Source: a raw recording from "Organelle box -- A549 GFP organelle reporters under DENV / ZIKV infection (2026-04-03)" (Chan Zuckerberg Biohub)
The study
Live A549 human lung adenocarcinoma cells, each well carrying one GFP-tagged organelle marker, were imaged in 3D every 6 h on a spinning-disk confocal. Wells were uninfected (two replicates), dengue-infected or Zika-infected. The collection allows organelle appearance and cell state to be compared across these conditions.

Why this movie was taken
It is one of 9 Zika fields (well D2) filmed with this marker; nobody chose it for what it shows. Left panel: GFP-tagged NCLN, an endoplasmic reticulum marker, as a maximum projection that may not span the full cell depth, shown with gamma 0.7 and fixed contrast; the brightest parts can saturate. Right panel: label-free phase of the same field, one plane. Scale 0.352 µm per pixel. There are 4 frames, at 0, 6, 12 and 18 h after the first frame; filming began a few hours after virus was added, exact delay and dose not given. No channel reports which cells are infected. Cells can move, divide or detach unseen between frames. Bleaching, drift and focus are uncorrected. Fields of one well may overlap and are not independent replicates.

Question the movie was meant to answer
In a well given Zika virus, do the NCLN signal, cell shape or cell number change over 18 h, and if so in which cells, compared with uninfected and dengue fields?

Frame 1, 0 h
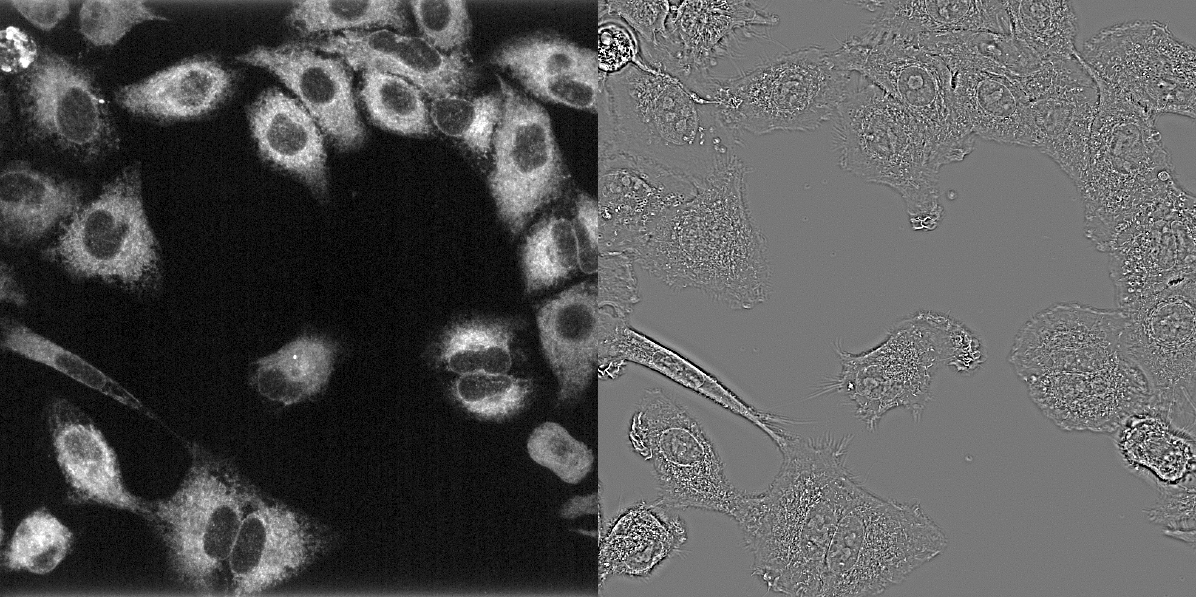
These A549 lung epithelial cells carry GFP on nicalin (NCLN), an ER membrane protein that works with NOMO and TMEM147 in the translocon machinery inserting multi-spanning membrane proteins. Because the outer nuclear membrane is continuous with the ER, the marker lies densest around the nucleus, thins into a lacy network toward the cell edge, and outlines dark nuclei with a faint rim. Zika depends on this organelle: in other work its polyprotein is made and threaded through ER membrane, and its RNA replicates in ER invaginations that often gather beside the nucleus. The experiment asks whether that burden reshapes the ER or kills cells.

At this first time point, already hours after virus addition, most cells look healthy: spread, adherent, with broad lamellae in phase, in loose islands around open substrate. Two spread cell bodies each hold paired nuclei, so they are binucleate or just-divided daughters. One cell's nucleus is indented by a patch of ER-marked cytoplasm, which could be an early viral compartment but equally an ordinary centrosome–Golgi recess. A spindle-shaped cell, a small cell with a bright NCLN dot, and a few rounded, phase-dense cells, one with very bright clumped marker, depart from the norm. Rounding can mean stress, death or mitosis, and no cell can yet be called infected.

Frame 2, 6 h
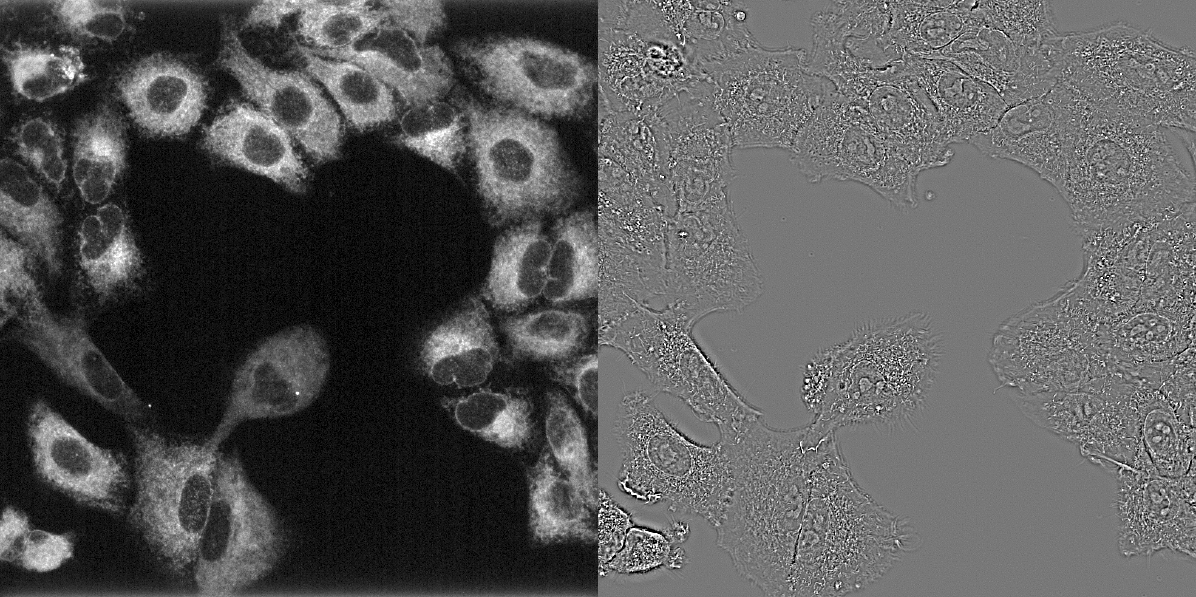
The culture is still growing and spreading, with no sign yet of field-wide cell death: the area carrying NCLN signal has risen from about 30% to 37% of the field. Both pairs I left open as binucleate or newly divided now look like separate cells: one pair's nuclei have moved apart, each with its own NCLN-marked ER, and a phase boundary runs between the other pair. The dumbbell-shaped rounded cell at the edge of the right-hand island is gone, and flattened cells lie there, fitting completed mitosis, though the division itself went unseen. The spindle cell has broadened, so its shape was not simply death. The brightly clumped material now lies against a flat cell with an intact, notched nucleus; it may be a remnant of a dying cell lying on a living neighbour rather than the same cell respreading. The small dim cell has enlarged, keeping its dot and trailing a process to its neighbour.

More cells now gather ER into a dense cap beside a notched or kidney-shaped nucleus. In other work Zika replication membranes cluster on one side of the A549 nucleus at the centrosome (PMC13288479), so virus and centrosome positioning are not rival explanations. Two capped cells beside the gap sit with nuclei touching and caps facing away, as newly parted sisters would, and uninfected fields of this series also contain one-sided ER and notched nuclei, so a cap alone does not mark infection. The small rounded cells at the lower left remain ambiguous.

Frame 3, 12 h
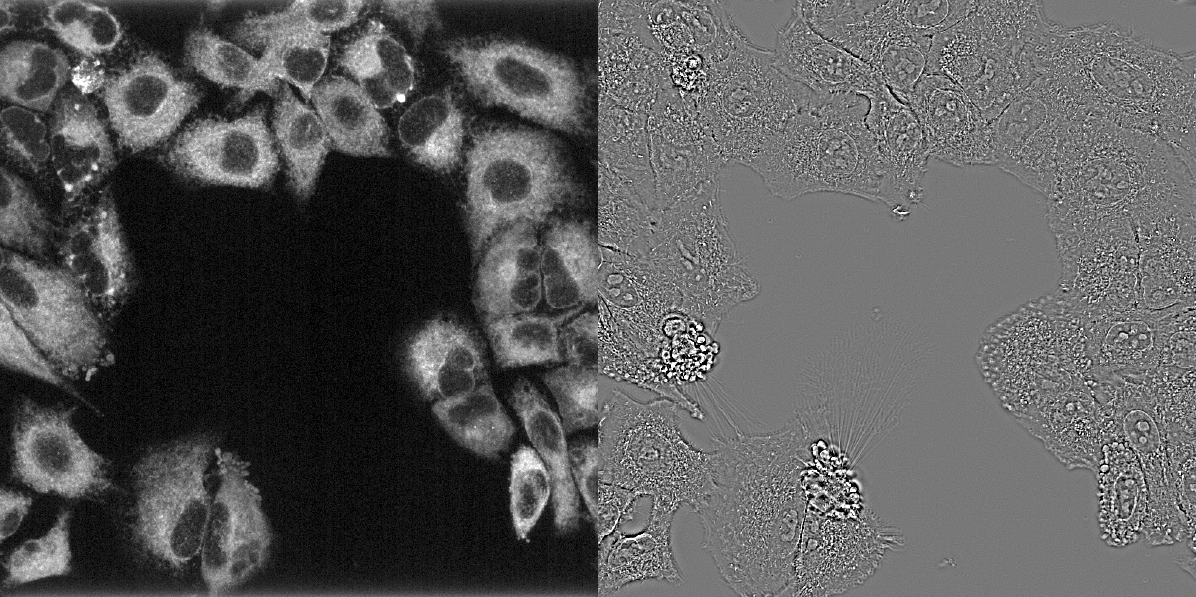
Some cells are collapsing, alongside a separate change in ER organisation in cells that stay flat. The dim cell with the NCLN dot has apparently retracted onto its neighbours: a blebbed, phase-dense body sits at the foot of a fan of retraction fibres tracing its lost footprint. A second blebbed body lies near the spindle cell's old place, but a tapered cell with smooth NCLN also lies there, so the spindle cell may have died or merely drawn in its tip. The blebbing suggests apoptosis more than smooth mitotic rounding, without proving it. Both bodies show little NCLN, perhaps because they rose above the projected depth. The bright clumped material is now a small ball, separate from the flat cell it lay against, probably a remnant of a dying cell. At the right-hand island's edge another cell has drawn in and grown surface blebs while keeping an intact nucleus.

The two capped cells beside the gap now scatter NCLN into bright puncta around their nuclei, yet remain flat; an upper cell looks similar. Isolated bright NCLN spots in the field rise from 9 to 17. Worsening remodelling is more than recent division should leave behind, and makes these plausible infected cells, although ER stress or ER-phagy could do the same, and if the gap-edge two are sisters they are not independent cases. The collapsing dim cell lacked a cap, so remodelling need not precede collapse. Elsewhere a right-hand nucleus has become deeply lobed, the lower-left rounded cells have spread, and most neighbours keep smooth ER.

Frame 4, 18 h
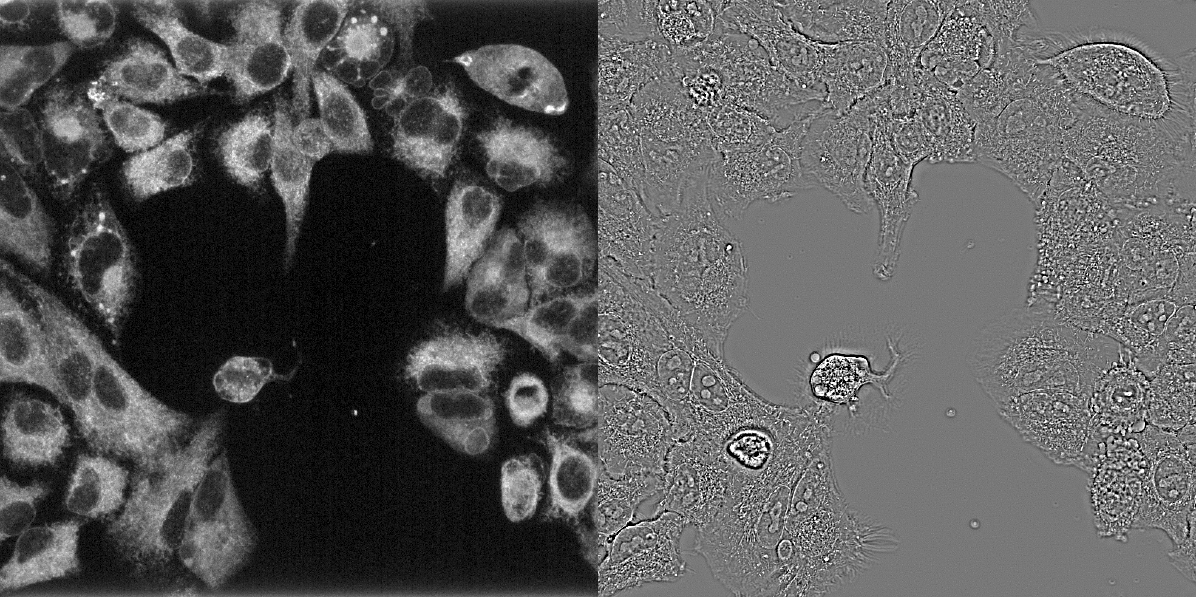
ER remodelling persists in a few living cells while most of the culture keeps smooth ER. The punctate cell at the gap edge is still flat, but its nucleus curls around a compact NCLN-rich mass of roughly 60 µm², with bright puncta outside; its neighbour has a similar mass. An upper cell has a larger one, about 130 µm², ringed by bright globules, with its nucleus split into lobes around it. Isolated NCLN spots rise from 17 to 24. In other work, Zika gathers ER into perinuclear compartments of 50–300 µm² by converging smaller clusters (PMC10754076), which would fit, though ER stress or a centrosome-centred ER could look alike. Beside that upper cell lie several NCLN-rimmed dark compartments, suggesting a fragmented or micronucleated nucleus, perhaps from faulty mitosis; an uninfected field of this series shows a smaller cluster of the same kind.

Two compact phase-dense bodies remain. One, in the open gap close to the dim cell's old footprint, has clumped, NCLN-rimmed contents and a branched process; if it is that cell, it has moved about 40 µm or partly re-extended. Two cells at the right-hand island's edge are now contracted and blebbed, one reduced to a small NCLN-bright ring. The upper-right cell is probably in mitosis: it has drawn into a lens fringed by retraction fibres, its nuclear outline is gone, and smooth NCLN surrounds an irregular dark core where chromosomes would exclude ER.

Left-island cells have bridged to the lower pair, so loss remains local. Without an infection marker, none of this can be assigned to Zika.

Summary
NCLN marks the ER membrane and the continuous outer nuclear envelope, the membrane system on which flaviviruses are known to build replication sites. At 0 h most A549 cells were flat, with a smooth, perinuclear-rich ER and a few rounded or spindle-shaped exceptions. By 6 h paired nuclei lay in distinct cells, probably after recent division, and several cells had dense ER caps beside notched nuclei. By 12 h two capped cells at the gap edge, perhaps sisters, carried bright NCLN puncta around their nuclei while still adherent. Separately, the dim, dotted cell had apparently retracted into a blebbed body over a fan of fibres; a second blebbed body may or may not be the former spindle cell. At 18 h a few flat cells combined puncta with a dense juxtanuclear ER mass of about 60–130 µm², one cluster showed many small nucleus-like compartments, two edge cells had contracted and blebbed, and one cell was probably in mitosis. Most cells kept a smooth ER, and islands filled in through spreading and probably division.

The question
Partly answered. In this Zika field NCLN distribution changes in a minority of cells: caps at 6 h, puncta at 12 h, puncta with compact masses at 18 h. Isolated bright NCLN spots rise from 3 to 9, 17 and 24, a count that includes some debris. Three uninfected fields stay at 0–5 throughout and show no cell combining puncta with a compact mass, although they do contain notched nuclei, one-sided ER and a lobed nuclear cluster. The effect is not uniform: a second Zika field rises only from 2 to 5, and a dengue field jumps from 4 to 18 at 18 h, partly from bright debris on its cells.

Shape changes are local. Phase-dense blebbed bodies appear here and in the dengue field but not comparably in the uninfected ones, where cells with beaded edges do occur. Nuclei counted by eye rise from about 29 to 43, so there is no net collapse; NCLN-covered area grows from 30% to 40% of the field, against gains of 13–18 points in the uninfected fields, which started at different densities. Typical NCLN brightness falls about 5%, less than the 12–19% fall in uninfected fields, so there is no Zika-specific dimming; bleaching and focus are uncorrected. Infected cells are unmarked, and one well per virus and few fields mean these differences are suggestive only.

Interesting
First, ER caps seem to precede puncta and then a compact mass in the same gap-edge cells. In other work Zika ER clusters converge into perinuclear compartments of 50–300 µm², increasingly from 16 h after infection (PMC10754076), and collect at the A549 centrosome like an aggresome (PMC13288479). That fits, but ER stress, ER-phagy or marker aggregation remain possible. I am moderately sure of the sequence, with 6 h gaps limiting identity, and unsure of the cause. Faster imaging followed by staining for dsRNA, NS3, LC3 and a centrosome marker would separate these.

Second, the dim cell that blebbed had no clear cap or puncta beforehand, and a compact body near its old footprint at 18 h bears a process. Death may be independent of visible remodelling, or some blebbing may be reversible. In other work RIG-I signalling protects A549 cells from Zika-induced apoptosis (PMC7349056), so sparse death would not be surprising. Confidence is low because identities are uncertain. Minute-scale imaging with caspase and membrane-integrity reporters would test it.

Third, an upper cluster at 18 h has multiple NCLN-rimmed compartments, and a right-hand nucleus is lobed at 12 h. Faulty mitosis could produce this, but so could vacuoles or overlapping cells. A similar, smaller cluster in an uninfected field points toward ordinary A549 instability. Confidence is low to moderate. DNA and lamin labelling, scored in all three conditions, would decide.

